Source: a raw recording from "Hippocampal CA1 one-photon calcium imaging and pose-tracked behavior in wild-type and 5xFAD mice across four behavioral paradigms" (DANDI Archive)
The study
A collection of miniscope recordings from dorsal CA1 of freely moving mice in open fields (plain, patterned floor, with objects) and a contextual fear task, made for asking how CA1 cells represent place, movement, objects and context across days, genotypes and treatments.

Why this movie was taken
One routine session of many, not chosen for its content. Wild-type male H02, 6 months, no drug listed, day 4 of 4 in a 44 x 44 cm arena with four fixed objects. GCaMP6s brightens as calcium rises in active neurons. Left: fluorescence through a GRIN lens. Right: local dF/F above each pixel's 30th percentile, diffuse background removed, black 0 to white +52.6%; field-wide changes show only on the left. Clip 0-59.52 s, from 263 s into the session; 7 raw frames averaged per frame (about 0.35 s), so fast events are blurred; 2.33 µm pixels; authors' motion correction; lossy compression. The animal is not shown. Scored: object 1 at 17.4-18.8, 36.8-41.7, 42.0-45.2 s; object 2 at 10.4-11.0, 11.7-15.5 s; object 3 at 58.2-59.5 s; object 4 at 33.4-34.6 s; rearing 0.2-1.2, 34.3-35.3, 49.2-50.2 s; corner 22.8-31.1 s. Two-second mean speed 1-11 cm/s.

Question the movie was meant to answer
Which CA1 cells change fluorescence, when, and does this relate to place, movement, rearing or objects?

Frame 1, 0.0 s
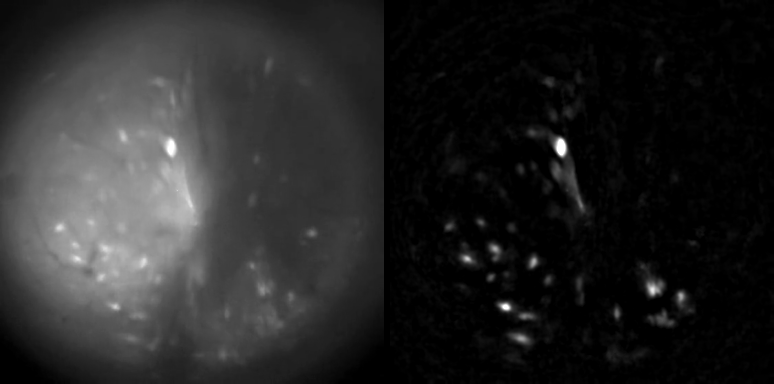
Pyramidal neurons of dorsal CA1 lie here in a thin layer beneath the GRIN lens. They receive input from CA3 and entorhinal cortex, while local interneurons limit how many fire together. In other recordings, many fire in bursts when the animal crosses a particular place, and some also vary with speed or objects. Spikes open voltage-gated calcium channels, and the calcium that enters brightens GCaMP6s. The CAG promoter driving the sensor is ubiquitous (PMC8426581), so an occasional bright body could be an interneuron or glial cell. Because this sensor fades over a second or more, a bright cell may report firing from before the frame. The movie asks whether such events follow the mouse's place, movement, rearing or object visits.

A sparse subset of cells already holds calcium above its own baseline. About twenty compact, soma-sized spots stand out, clustered in the lower part of both halves, and one cell beside the central dark band is by far the strongest. The faint streak trailing from it may be a process, or scattered light along a tissue edge. The dimmer half still contains active cells, so its darkness probably reflects weaker labelling, overlying tissue or a vessel rather than silent neurons.

Rearing is scored from 0.2 s, so this frame barely overlaps its start. Much of this activity could precede it, and one frame cannot link the two.

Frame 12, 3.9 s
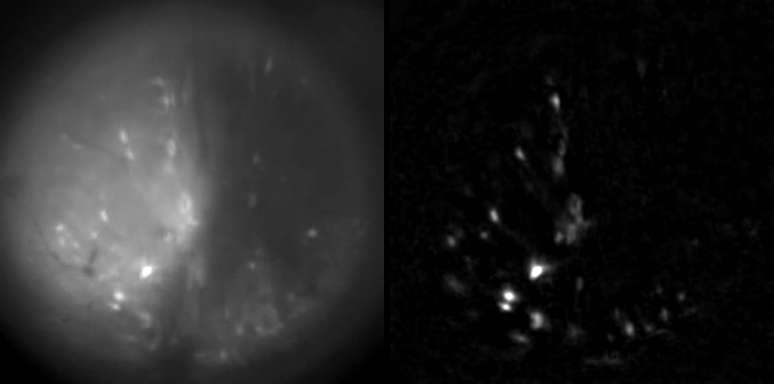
The active set turns over within four seconds, with different CA1 neurons firing in succession. The cell that dominated earlier dims steadily until about 2.5 s, as expected when spiking has stopped and calcium is cleared while GCaMP6s slowly releases it. Its streak fades too, mostly by 1.4 s, so it reflected activity, in a process or in defocused neighbours, rather than a fixed tissue edge.

Two spots along the central band rise abruptly at about 0.4 s, peak by 0.7 s and then decay. A lower-left cell that had faded by 2.1 s brightens again by 2.5 s, so it probably fired a second burst; a close neighbour joins it by 2.8 s, together with a cell near the top of the band. Just above the pair, another cell goes from faint to the brightest in the field by 3.9 s. The hazy patch beside the band is probably several deeper cells or neuropil.

The band spots coincide with the scored rear (0.2-1.2 s), but once is not evidence of tuning. The later cells rise after it ends, while the mouse stays by the wall and averages only about 1-3 cm/s, so fast running does not explain them; small changes of place or heading remain possible.

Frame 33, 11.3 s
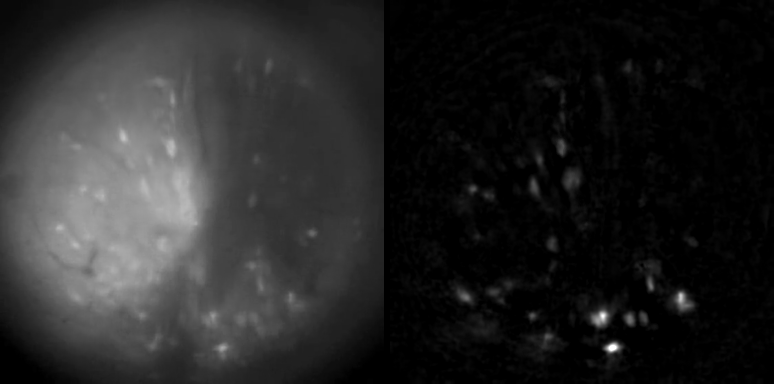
Active CA1 neurons continue to turn over, and by 11.3 s the strongest activity has moved from the brighter half to a group low in the dimmer half. The lower-left pair dims by 5.0 s and nearly disappears by 6.4 s, while the cell above it stays bright to about 7 s, probably because it keeps firing. The upper-band neuron that dominated at 0 s very probably fires again, rising by 4.6-5.0 s and once more by 6.4 s, each time with a streak reaching the hazy patch, perhaps a dendrite or overlapping cells. A close neighbour flares beside it at about 8 s.

Other cells start one after another rather than together: one nearer the band at 6.7 s, one below it at 7.1 s, then several elongated lower-left sources from 7.4 s. Fixed tissue detail keeps its sharpness, so a focus shift explains little of this. The hazy patch briefly becomes a dim-centred body about 35 by 70 µm (7.1-7.8 s), too large for one sharply focused CA1 soma, so it is probably an out-of-focus cell or several cells.

One dimmer-half cell is rising by 9.9 s, before the object 2 visit scored at 10.4 s; about five neighbours are bright by 11.3 s. This supports the earlier view that the dim half is not silent. The group could reflect approach, place or the object, and one visit cannot separate these.

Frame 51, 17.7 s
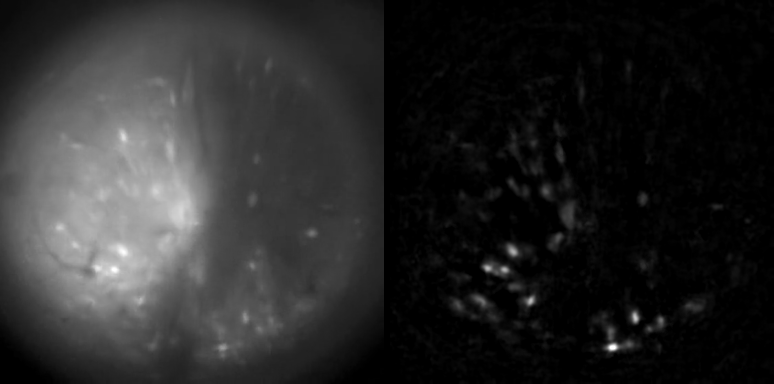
CA1 activity passes from the dimmer-half group to a new set in the brighter half, but not as one block. A lower-left cell flashes alone at 11.7 s and fades within about a second, while most of the dimmer-half group fades by 12.4 s. During the object 2 visit a new cell, lying between the earlier pair, jumps to become the brightest in the field at 12.8 s, and one neighbour brightens again by 13.5 s. The new cell stays at the display limit to about 15 s and then dims through 17.7 s, as slow GCaMP6s decay or weakening firing would produce. The lowest cell dims to 13.8 s, climbs again by 14.5 s and stays bright beyond the visit's end at 15.5 s. This second rise points to repeated bursts, and object contact alone does not explain their length.

At 14.2-14.5 s band neurons, the hazy patch and elongated lower-left sources brighten together, then largely fade by 15.6 s. Fixed tissue detail does not sharpen, so brief shared drive fits better than a focus shift.

Between 16.7 and 17.7 s about five lower-left cells light up. Diffuse light also rises about 10% above the preceding seconds in both halves, so it is a field-wide change, perhaps blood flow, tissue movement or out-of-focus activity, rather than local firing. The object 1 visit starts at 17.4 s, so the lower-left cells could reflect the object, its location or the approach.

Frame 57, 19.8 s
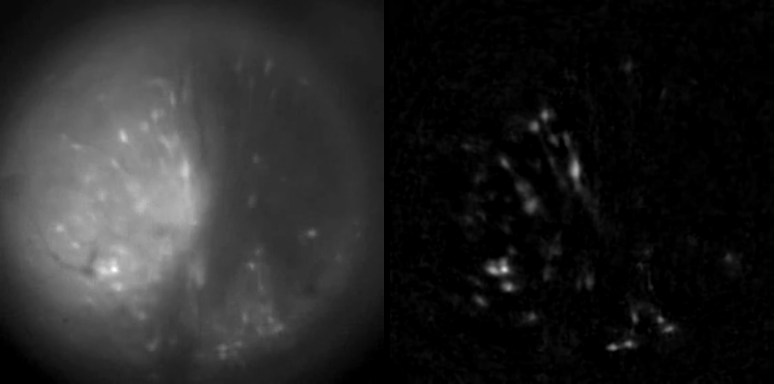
CA1 cells activate in a staggered order through the object 1 visit (17.4-18.8 s) and just after it, rather than as one object-locked burst. In the lower-left cluster, the upper cell peaks at 18.1 s and is faint by 19.1 s, while a neighbour in the pair below climbs to become the brightest there at 18.8 s, then declines slowly. Its rise within a frame or two suggests fresh spiking, and the slower fall fits calcium clearance and GCaMP6s decay.

Along the band, the hazy patch loses its compact form, an upper neuron brightens at 18.4 s, and another below it strengthens by 19.5 s with a streak attached. Two more cells farther up appear at 19.8 s, after the visit, so departure, movement or a new place may drive them.

The diffuse glow stays about 10% above the surrounding seconds in both halves to about 18.8 s, then falls. Because it is field-wide, blood volume, tissue movement or scattered light from out-of-focus tissue fits better than activity confined to the brighter half. In the dimmer half, the long-active lowest cell finally fades.

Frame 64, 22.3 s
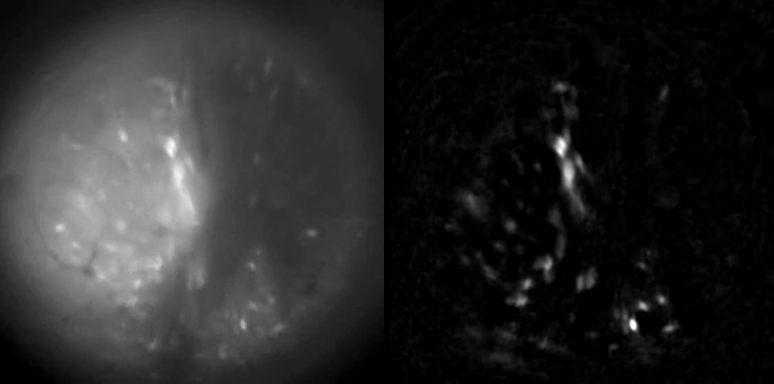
CA1 neurons keep handing activity on, first to cells at the lower end of the central band, then to its upper edge. As the object 1 lower-left pair and streaked band neuron fade, one cell left of the lower band rises at 20.2 s and peaks at 20.5 s. By 21.3 s it is dimming, while two adjoining cells within the band, one lower-left cell and one dimmer-half cell are bright. They then decline together, which suggests a brief shared input followed by calcium clearance.

A tapered source in the former hazy-patch area appears by 21.6 s, resembling a soma with a proximal dendrite, though blurred overlapping cells could look similar. At 22.3 s the upper band flares within one frame, with a long streak, as a different dimmer-half cell becomes very bright. The flare lies on the neuron that was bright at 0 s and again at 4.6-8.5 s, so this cell fires repeatedly. Fixed tissue detail keeps its position and sharpness across the change, so burst firing explains it better than a focus shift.

No behaviour is scored here. The mouse leaves the arena centre for the wall at 21.7 s and corner occupancy begins at 22.8 s, so approach or changing place could drive the last events.

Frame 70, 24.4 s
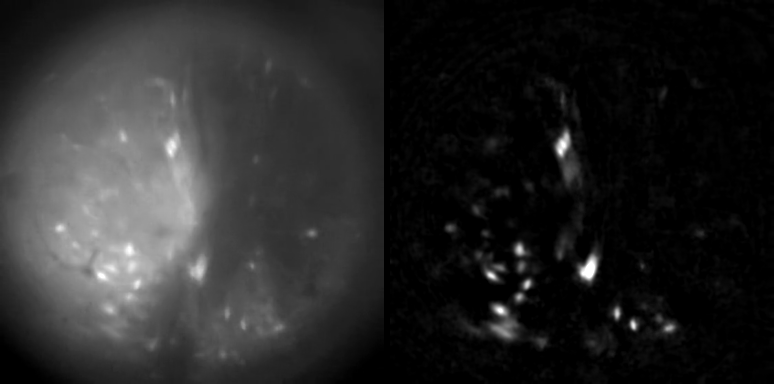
CA1 activity passes from the upper band to its lower end and the lower-left cluster as the mouse enters a corner (scored from 22.8 s). The upper band neuron stays bright until about 24.1 s, then weakens. This persistence supports real firing behind the 22.3 s flare. Its streak fades sooner, perhaps because a dendrite clears calcium faster than the soma, or because the streak belongs to other cells.

In the dimmer half, the bright cell declines while its neighbour rises at 23.4 s and peaks at 23.7 s, another staggered handover. The lower band source dims to 23.4 s, then climbs over three frames to become very bright, with a tapered extension, suggesting renewed bursting.

At 24.4 s several lower-left cells brighten within one frame, and the active area in the field grows by more than half. Fixed tissue detail is no sharper than before, so shared excitatory input is the likelier cause. The corner, slowing or turning might drive this, but one entry cannot separate them, and the upper band and dimmer-half activity began before it.

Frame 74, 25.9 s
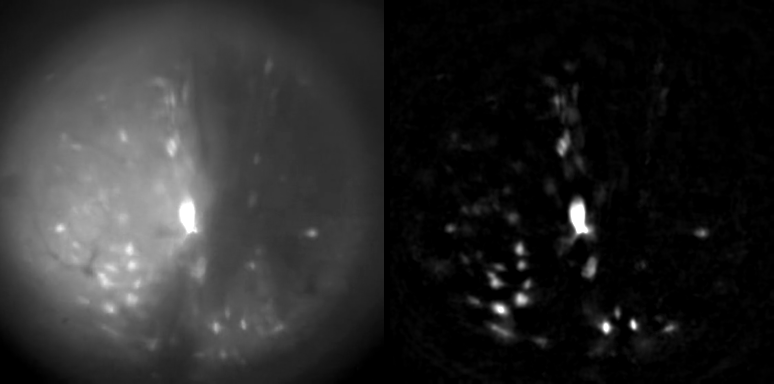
CA1 is now in its most widespread activity so far, and one neuron, or a tight group, in the middle of the central band fires very strongly while the mouse stays in the corner. It is faint at 24.8 s, exceeds the display limit by 25.2 s and stays there through 25.9 s. Such a steep rise fits a dense burst carrying much calcium into the cell; the plateau could be continued spiking or slow GCaMP6s decay. The source is more than twice as long as neighbouring somata, with short branches at its lower end, so it may be a soma plus proximal dendrites, overlapping cells or scattered light. Its neighbours keep their positions and sharpness, which argues against a focus shift.

Meanwhile the lower band cell declines steadily, as if its burst had ended. In the dimmer half, a new cell appears at 25.2 s and becomes the brightest there as an adjacent cell fades. Much of the lower-left cluster stays lit, with one cell strengthening at 25.9 s. Even without the mid-band source, the active area is more than double its usual extent, so many cells are recruited together, probably by shared excitation.

These rises come two to three seconds after corner entry, so entry alone does not explain them; position, heading or slowing might.

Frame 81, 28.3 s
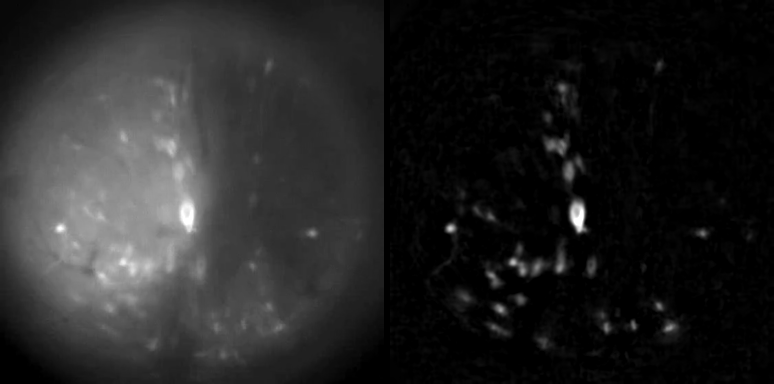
The mid-band burst is ending, while its neighbours take turns firing and overall activity crests near 27.3 s with the mouse still in the corner. The source stays at or near the display limit to about 27.6 s, then shrinks as calcium clears, and its short lower branches fade. From 28.0 s a dim centre shows inside a bright rim. The rim is about 35 by 65 µm, roughly twice as large as the compact spots here and well above a CA1 pyramidal soma, which averages about 19 µm even in humans (PMC11106460). An out-of-focus cell, several adjoining cells or a large interneuron therefore fits better than a sharply seen pyramidal soma with a dark nucleus.

One lower-left cell peaks around 26.2-26.6 s. Two cells above it jump at 26.6 s, just as the lower band cell brightens again, suggesting a renewed burst with partly shared input. A dimmer-half cell follows at 26.9 s, and band cells above the strong source by 27.6 s. All this occurs within one corner stay, so corner occupancy alone does not set each cell's timing.

A far-left cell brightens from 26.6 s and stays bright, and by 28.3 s a thin winding line runs outward from it, probably its neurite. The lower-left cells are fading by then, as their bursts end.

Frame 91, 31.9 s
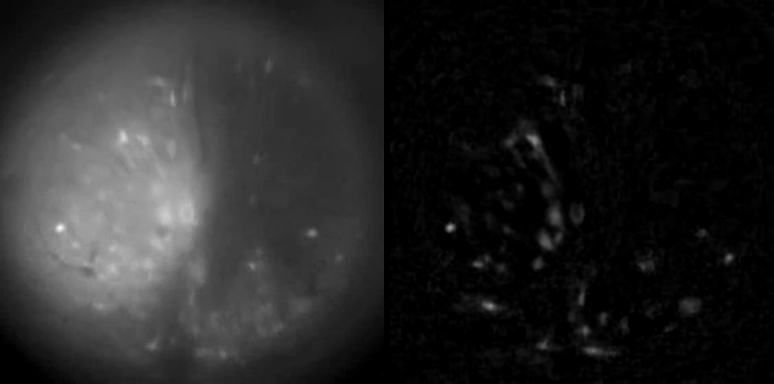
The widespread activity collapses while the mouse is still in the corner, leaving the mid-band source to clear its calcium as a sparse set of other CA1 cells takes over. The active area falls several-fold between 28.0 and 29.4 s, well before corner exit at 31.1 s, so corner occupancy did not sustain it. The mid-band signal falls from 28.3 s to a faint ring at 31.9 s, with no clear renewed rise. The ring keeps its place and nearly its size as it fades, so it is a fixed structure rather than glare from the burst, but its size still leaves an out-of-focus cell or a group of cells possible. Several seconds of decay fits a heavy calcium load plus slow GCaMP6s release. Its tapered lower process survives to about 30.1 s but fades before the main body.

Its left neighbour rises at 29.4 s. The lower-left row fades as one cell there brightens at about 30 s, and another above it follows at 31.2 s. A dimmer-half cell peaks near 29.4 s, then two farther out appear by 30.8-31.2 s.

Most of this handover precedes corner exit, so exit did not start it. Diffuse light builds by about 7% from 29.1 s in both halves alike, so it is field-wide rather than local neuropil activity; the stretched sources at 31.9 s are probably cells or processes at other depths.

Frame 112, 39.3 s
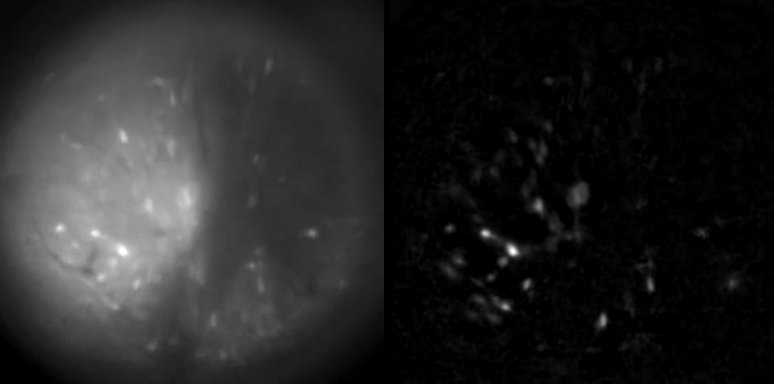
CA1 activity moves from an upper-band neuron to the lower-left cluster as the mouse goes from object 4 to object 1. The upper-band neuron, very probably the one that fired at 0, 5 and 22.3 s, is faint at 32.9 s and very bright in the frame beginning at 33.3 s, which straddles the start of object 4 contact (33.4-34.6 s); it then declines through the rear (34.3-35.3 s). Its firing could begin during approach or at contact, but rearing did not start it, and its earlier bursts away from objects argue against object 4 tuning. Its streak toward the mid-band fades faster than the soma, as at 22.3 s, perhaps a dendrite or overlapping cells.

As object 1 contact begins at 36.8 s, many scattered cells are modestly active. One lower-left neuron rises with it, dominates from 37.2 to about 38.3 s, then dims as two others above it become the brightest by 39.3 s, probably through successive bursts. The brighter of these is the upper cell that also fired during the first object 1 visit, a possible object or place signal; the neuron that rose first was quiet then. In other work neighbouring CA1 cells do not share place or object tuning (PMC12933062), so the cluster's activity alone means little.

A rounded mid-band source with a thin process appears by 39.0 s. It lies about 45 µm from the former ring, so it is probably another structure.

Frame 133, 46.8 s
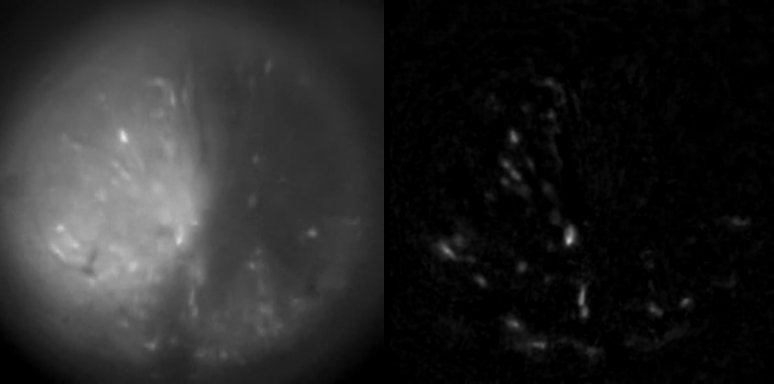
Different CA1 neurons fire in succession while the mouse stays at object 1, so contact alone does not set their timing. The lower cell of the lower-left pair is still bright at 40.4 s, as a broad patch low in the band glows briefly; by 41.5 s the pair has faded and an upper-band neuron shows a very strong burst. Its streak toward the mid-band again fades before the soma. This neuron lies about 45-50 µm from the one that fired near object 4, so it is a different cell, and the two bursts together say nothing about repeat firing.

A cell between the cluster and the band peaks near 43.2 s, while the upper lower-left cell that led at 39.3 s rises again, more weakly, at about 43 s. A lower-band cell with a curved, probably dendritic process follows by 44.3 s. These dim as calcium clears, and several upper cells rise by 45.3 s, around the visit's end (45.2 s).

The rounded mid-band source shows a dim centre at 40.4 s and spans about 45-50 µm, so like the earlier ring it is larger than a single in-focus pyramidal soma. Tissue shifts sideways by less than about 2 µm, so it is not that ring displaced.

By 46.8 s activity is weaker and scattered, led by a cell at the band's edge; streaked sources elsewhere may be processes or cells at other depths.

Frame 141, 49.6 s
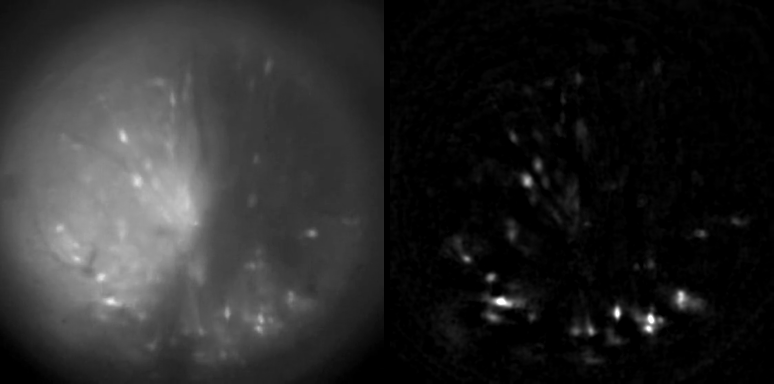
CA1 neurons low in the dimmer half are recruited one after another, beginning as the mouse reaches the wall (47.8 s) and about a second before it rears (scored from 49.2 s). One cell is faint at 47.8 s and very bright by 48.2 s, as a lower-band source with an upward, possibly dendritic streak also rises. A tight cluster farther out follows at 48.5 s and strengthens by 49.2 s, when a still more lateral cell is bright. These steep rises fit bursts, and their staggered onsets argue against a single focus shift. Preparation, movement or the new place could drive them, but rearing cannot have started the sequence. At least two of these cells were also bright during the object 2 visit, and the first was bright in the corner at 23.7 s; their return by the wall, with no object scored, weakens any object-specific reading.

Meanwhile the band-edge cell clears its calcium by 49.2 s, and a lower-left cell peaks near 47.5 s, then declines. During the rear, another lower-left source flares at 49.6 s with a sideways smear. Fixed tissue detail barely moves, so the smear and the fan of streaks beside the band are more probably out-of-focus cells or processes than tissue displacement.

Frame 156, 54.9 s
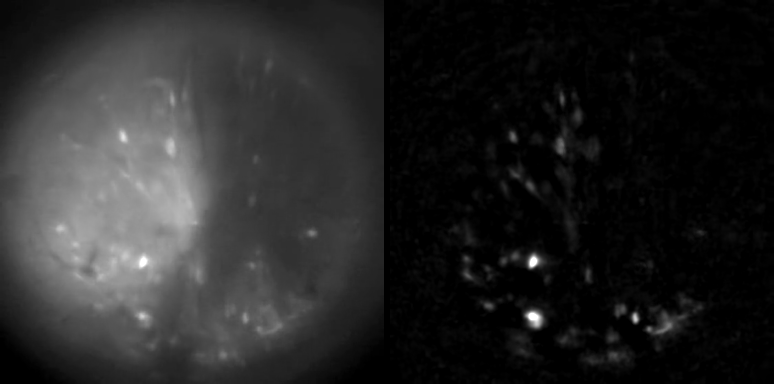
A few CA1 neurons fire very strongly in turn from the last moments of the rear (ends 50.2 s) and afterwards, when nothing is scored. In the dimmer-half cluster, one cell reaches the display limit at 50.0 s, then shrinks and dims through 54.9 s, as calcium clearance and slow GCaMP6s decay would produce. It lies exactly where the brightest cell of the object 2 visit was, so one neuron very probably fired in both settings and is not specific to object 2 or to rearing. A lower-left cell near the band, also active at 7.1-9.6 s, rises at 50.7 s and is very bright by 51.4 s. It dims only a little by 53.9 s, then looks broader at 54.9 s, perhaps from renewed spiking or a neighbour joining. Directly above it, another cell appears by 54.9 s. The last two rises follow the rear, so movement, posture or place remain possible drivers.

The smeared lower-left source from 49.6 s keeps its place and fades by 52.4 s, which favours real activity over displacement.

Thin lines appear in the upper dimmer half (52.4-53.1 s) and curve beneath its bright cell (52.4-54.9 s). They could be active neurites, though vessel or tissue edges could look similar. Fixed tissue detail keeps its sharpness, so the changing shapes in the brighter half more probably come from cells at different depths taking turns.

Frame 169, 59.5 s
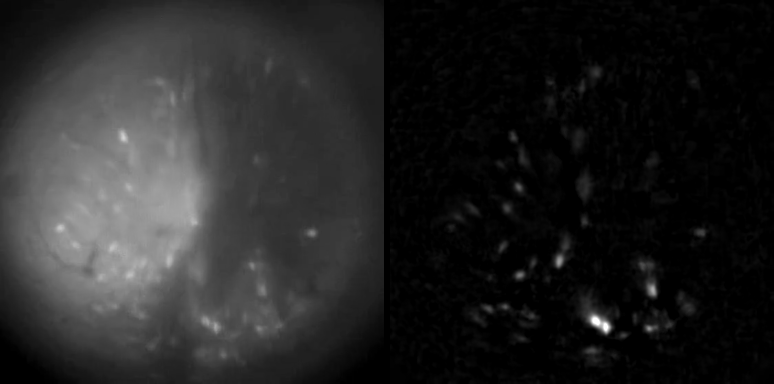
CA1 activity passes from two lower-left neurons through the dimmer half and central band, ending in a strong burst during the first second or so of the object 3 visit (from 58.2 s). The lower of the two fades by 56.3 s, leaving a small spot beside a dim, broader source, which favours a joined neighbour as the cause of its earlier widening. The upper stays bright to 58.1 s, probably through repeated spiking.

Two dimmer-half cells, one with an upward, possibly dendritic streak, flare at 56.0-56.3 s and then weaken. Two lower-left cells and a band source jump at 56.7 s, more than a second before contact, so approach, movement or place could drive them. The band source matches one of the spots that rose with the first rear, yet no rear is scored now. At 58.1 s the band shows a rounded body, again about 35 by 55 µm, linked by a thin process to lower spots, perhaps an out-of-focus cell and dendrite or overlapping cells.

One cell just beyond the band's lower end, absent at 58.1 s, is bright by 58.8 s, and its neighbour joins by 59.5 s. Their timing fits object 3, its location or stopping. But the first very probably fired in the corner (25.2-28.0 s) and the second around object 2 (12.8-14.9 s), so neither responds only to object 3.

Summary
Dorsal CA1 represents experience through sparse firing: CA3 and entorhinal inputs excite pyramidal neurons, inhibition limits how many fire, and spike-driven calcium brightens GCaMP6s. Here small groups activated in succession, and individual cells then dimmed over seconds as calcium cleared and the sensor released it. Several cells fired repeatedly in different settings: one upper-band neuron dominated at 0 s, 4.6-8.5 s and 22.3-24.1 s and again at the start of object 4 contact (33.3 s), and one dimmer-half neuron burst during object 2 (12.8 s) and at the end of the last rear (50.0 s). Lower-left and band cells were active around object 1 (16.7-19.8 s). The largest event was a surge across both halves at 24.4-28.3 s, in the corner, including a mid-band burst that left a faint ring by 31.9 s; the surge had collapsed by 29.4 s with the mouse still there. A different upper-band neuron burst at object 1 (41.5 s). Dimmer-half cells rose from 48.2 s, before the last rear, and two cells beyond the lower band from 58.8 s, at object 3. Tissue shifted sideways by less than about 2 µm and fixed detail stayed similarly sharp, so motion explains little of the turnover; small depth shifts are not excluded.

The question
Partly. The movie shows which cells change and when, but not what drives them. Activity did not follow two-second mean speed, either overall or cell by cell beyond chance, and new events were no commoner during object visits or rears than elsewhere. The active area was about twice as large in the corner as elsewhere, more than shifted labels usually gave, but this came from one four-second surge in one stay. The best object candidate is a lower-left cell strongly active only within object 1 stays (17.7-18.8 and 39.3-41.1 s, weakly at about 43 s); the number of such cells is within chance. The pair that fired at object 3 had very probably fired earlier in the corner and at object 2. In a recording from another, motionless mouse the active set also turned over, though more slowly, so locomotion is not required. Place needs tracked position, more visits, per-cell traces and shuffled controls.

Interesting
1. The mid-band burst was the largest source, though other cells stayed bright longer, and it left a dim-centred ring about 35 by 65 µm, too big for one sharply focused pyramidal soma. It could be an out-of-focus cell, several cells together or a large interneuron. A dendritic plateau, which in other work can create place fields (PMC8776257), is possible but unproven. Test with two-photon imaging of the same spot, histology, and whether it fires there on later visits.

2. Several compact cells stay bright in raw fluorescence at 0.0, 19.8, 25.9, 46.8 and 59.5 s while their dF/F is mostly weak. Most of these spots are also present in a day 1 recording of this mouse, so they are stable. Two of the brightest still show transients (about 26-28 and 27-35 s), so those are probably living cells that overexpress GCaMP or fire tonically; others may be autofluorescent. Test with calcium-independent excitation, two-photon imaging and histology for nuclear filling and interneuron markers.

3. Diffuse light rises and falls together in both halves, peaking about 10% above the surrounding seconds at 17.7-18.8 s, and fixed detail mostly brightens with it. That favours a field-wide cause such as blood volume or tissue position over neuropil activity on one side, with scattered light adding at the peak; my confidence is moderate. Test with a calcium-insensitive reporter, head acceleration and hippocampal field potentials.

